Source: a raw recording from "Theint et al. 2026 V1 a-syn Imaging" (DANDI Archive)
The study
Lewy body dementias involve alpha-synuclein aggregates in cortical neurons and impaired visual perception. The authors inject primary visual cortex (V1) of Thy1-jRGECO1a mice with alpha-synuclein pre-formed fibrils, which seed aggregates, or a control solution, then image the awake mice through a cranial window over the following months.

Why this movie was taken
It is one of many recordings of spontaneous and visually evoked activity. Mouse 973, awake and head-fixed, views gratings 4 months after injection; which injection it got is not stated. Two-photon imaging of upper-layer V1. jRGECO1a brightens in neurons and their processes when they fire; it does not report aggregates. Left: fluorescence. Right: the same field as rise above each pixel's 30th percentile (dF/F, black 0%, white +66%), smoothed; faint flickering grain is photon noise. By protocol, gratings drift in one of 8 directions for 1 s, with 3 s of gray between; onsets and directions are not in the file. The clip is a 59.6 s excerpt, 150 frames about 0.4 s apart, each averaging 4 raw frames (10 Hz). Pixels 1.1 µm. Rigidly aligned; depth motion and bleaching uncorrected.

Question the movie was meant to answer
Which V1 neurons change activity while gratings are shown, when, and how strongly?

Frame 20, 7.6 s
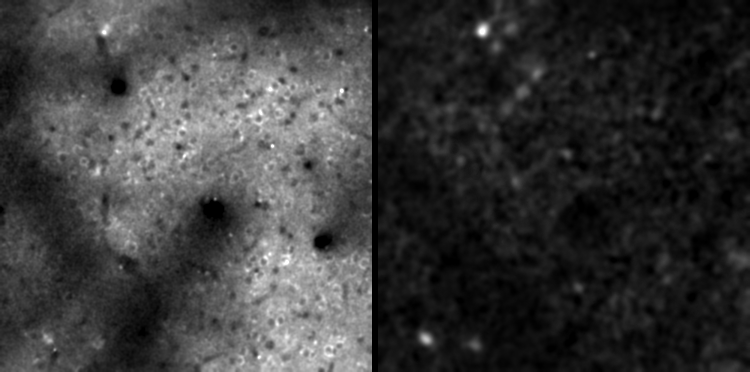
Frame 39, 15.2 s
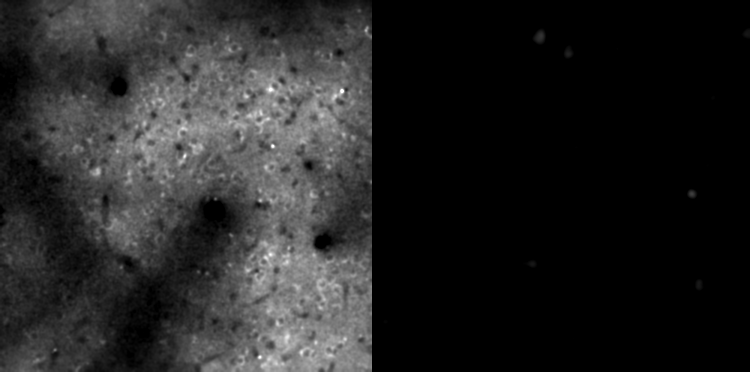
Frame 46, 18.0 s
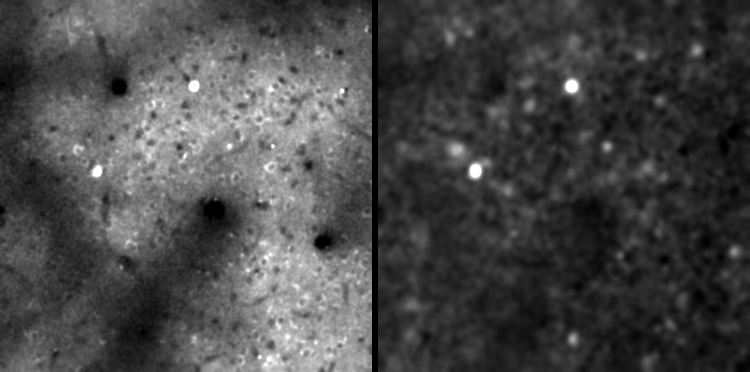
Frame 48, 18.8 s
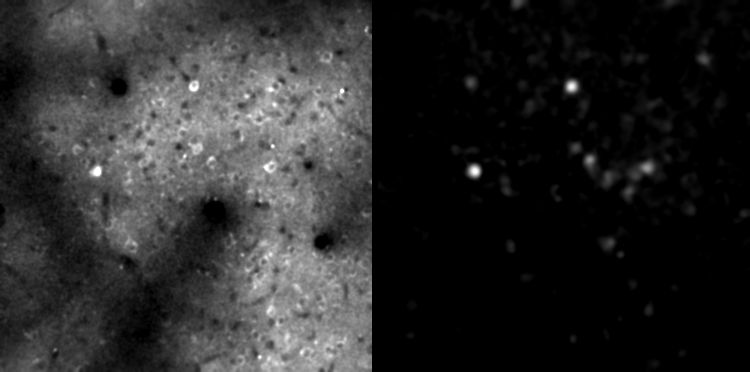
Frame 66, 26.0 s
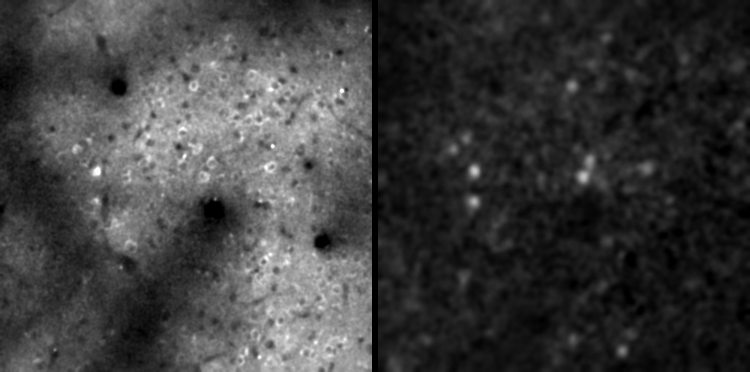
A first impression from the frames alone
The pair's strengths seem to repeat after 32 s, or eight 4 s cycles, as a fixed order of eight directions would produce. By the notes, turns 32 s apart resemble each other. Both cells are strong at 18 and 50 s. The left cell is strong nearly alone at 6 and 38 s. Both are moderate near 10 and 42 s. Responses are weak at 34 s and small at 2.4 s. Turns 16 s apart often differ: 18 versus 34 s, 30 versus 14 and 46 s, 38 versus 54 s. Eight directions at one per 4 s take 32 s, so a fixed presentation order would do this, and the missing stimulus order might be partly readable from the cells. This is inference from about one repeat. The matches at 22/54 and 26/58 s are only rough, and the soma above the central vessel (25.2, 33.2, 37.2, 41.2, 53.2 s) does not show a 32 s repeat.

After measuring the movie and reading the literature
Visual responses repeat every eight gratings, 32 seconds
While a mouse watches moving stripes, the pattern of responding visual-cortex cells tends to come back every eighth stripe presentation (32 s), in four of four stripe recordings from three mice and not in two dark-screen recordings, which is best explained by the eight directions being shown in one fixed repeating order.

The test that would settle this, comparison with the stimulus log or the full recording, could not be run. What follows is evidence from the cells alone.

Neurons in mouse V1 prefer particular grating directions. If directions are repeated in the same order, each cell's run of strong and weak responses should repeat too. The reader suspected this from two bright cells whose strengths seemed to recur after 32 s, eight 4 s turns.

That observation holds for both cells. The left cell gives 0.49 and 0.44 at 18 and 50 s, and 0.28 and 0.28 at 6 and 38 s; the upper gives 0.57 and 0.58 at 18 and 50 s. Their lag-8 correlations are 0.81 and 0.83 (p=0.017, 0.013). The 14/46 s turns do not match, and the soma above the vessel does not repeat. Seven pairs are few, and the tallest peaks are clipped.

In the wider population of the main movie the effect is modest: lag 8 is first of twelve lags (p=0.020, 60 ROIs; 0.06, all), but only 3 of 7 pairs are positive, and unclipped ROIs alone give p=0.14. The case rests on repetition. Lag 8 ranks first in 4 of 4 grating movies from three mice, pooled z 6.1. A free one-to-one match of turns lands on lag 8 in 2, 4, 7 and 4 of 7 turns, where chance gives about one. In 2 of 2 black-screen movies there is no 4 s rhythm and lag 8 is at chance. Mouse 122 depends on response window and phase, and an earlier badly phased analysis missed it.

A fixed, repeated order of eight directions is the best explanation (about 92%). Fresh randomisation would not favour the same lag in four recordings; a slow internal rhythm would not give a peak one turn wide. Whole-field brightness also repeats in mouse 307, but not in mouse 122, whose cells do. Averaging, excerpting and baseline choice cannot single out lag 8, and frames are not looped.

Lag 3 is raised in 3 of 4 movies, which argues against simple ascending steps, but the order could not be decoded or aligned between movies.

The record does not state the order and the paper could not be read. Fixed-order gratings are ordinary: PMC8397766 presents 12 directions in order on every repeat. The finding helps anyone reusing these files to group turns without a log. It concerns the protocol rather than new biology, and says nothing about alpha-synuclein.

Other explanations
1. Freshly randomised order in each block, matched by chance. For: only one repeat per clip; 4 of 7 main-movie pairs do not match. Against: the same lag 8 wins in 4 of 4 movies and 7 of 7 turns match in mouse 307. About 4%.
2. A slow internal rhythm near 32 s. For: possible in awake mice. Against: vectors are mean-removed across cells; lags 7 and 9 are low; 0 of 2 dark movies show it. Only two dark movies, and one is another month. About 2%.
3. Screen light or whole-field brightness repeating. For: global lag-8 r=0.42, 0.58, 0.78, -0.18 (p=0.16, 0.08, 0.017, 0.67). Against: lag 8 stays first with surround-subtracted, mean-removed vectors, and mouse 122 repeats in cells without a global repeat. About 1%.
4. Processing. Averaging 4 raw frames makes a turn exactly 10 frames but cannot favour lag 8 over lag 7 or 9; the percentile baseline was not used (left panel measured); no looped frames; selecting 4 s-locked ROIs does not matter; clipping does matter in the main movie (unclipped ROIs p=0.14) but not in the other three (p<0.006). About 1%.

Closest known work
PMC8397766 (opened) is nearest: mouse V1 two-photon, 12 grating directions 'presented in order', 8 repeats, gray between. Same: a fixed repeated direction sequence. Different: the order there is stated and ascending; here it is inferred from cells. What is left as new is only that these deposited files behave as if fixed-order, and that this can be read without a log.
PMC4040453 (opened at passages): template matching of V1 responses to 8 directions. Same: single-trial patterns identify direction. Different: labels known.
PMC9629826 (opened at passages): gratings in random order; a contrasting protocol.
PMC8643497 (opened at passages): cortical dysfunction after alpha-synuclein seeding; matched passages say nothing on grating order.
PMC3662720 (not opened; found): adaptation shifts mouse V1 orientation tuning; a lead only.

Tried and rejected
- A first population pass with a poorly chosen response phase was mixed: mouse 307 p<0.001; the two mouse-973 movies p=0.015-0.07; mouse 122 p=0.98 (22 locked ROIs) and 0.23 (all). The phase was then set from the mean rise of cycle-locked cells, without reference to lag, and tested again. All ten phases are reported in a check.
- A continuous frame-lag curve with the cycle mean removed peaks near 32 s in the main and mouse-307 movies; mouse 122 peaks at 48 s instead.
- Matching the same cells between the two mouse-973 grating movies: same field, different depth, so not done.
- Aligning folded 8x8 similarity matrices between movies: no consistent start.
- Reading opposite directions from lag-3 edges: no clear pattern.

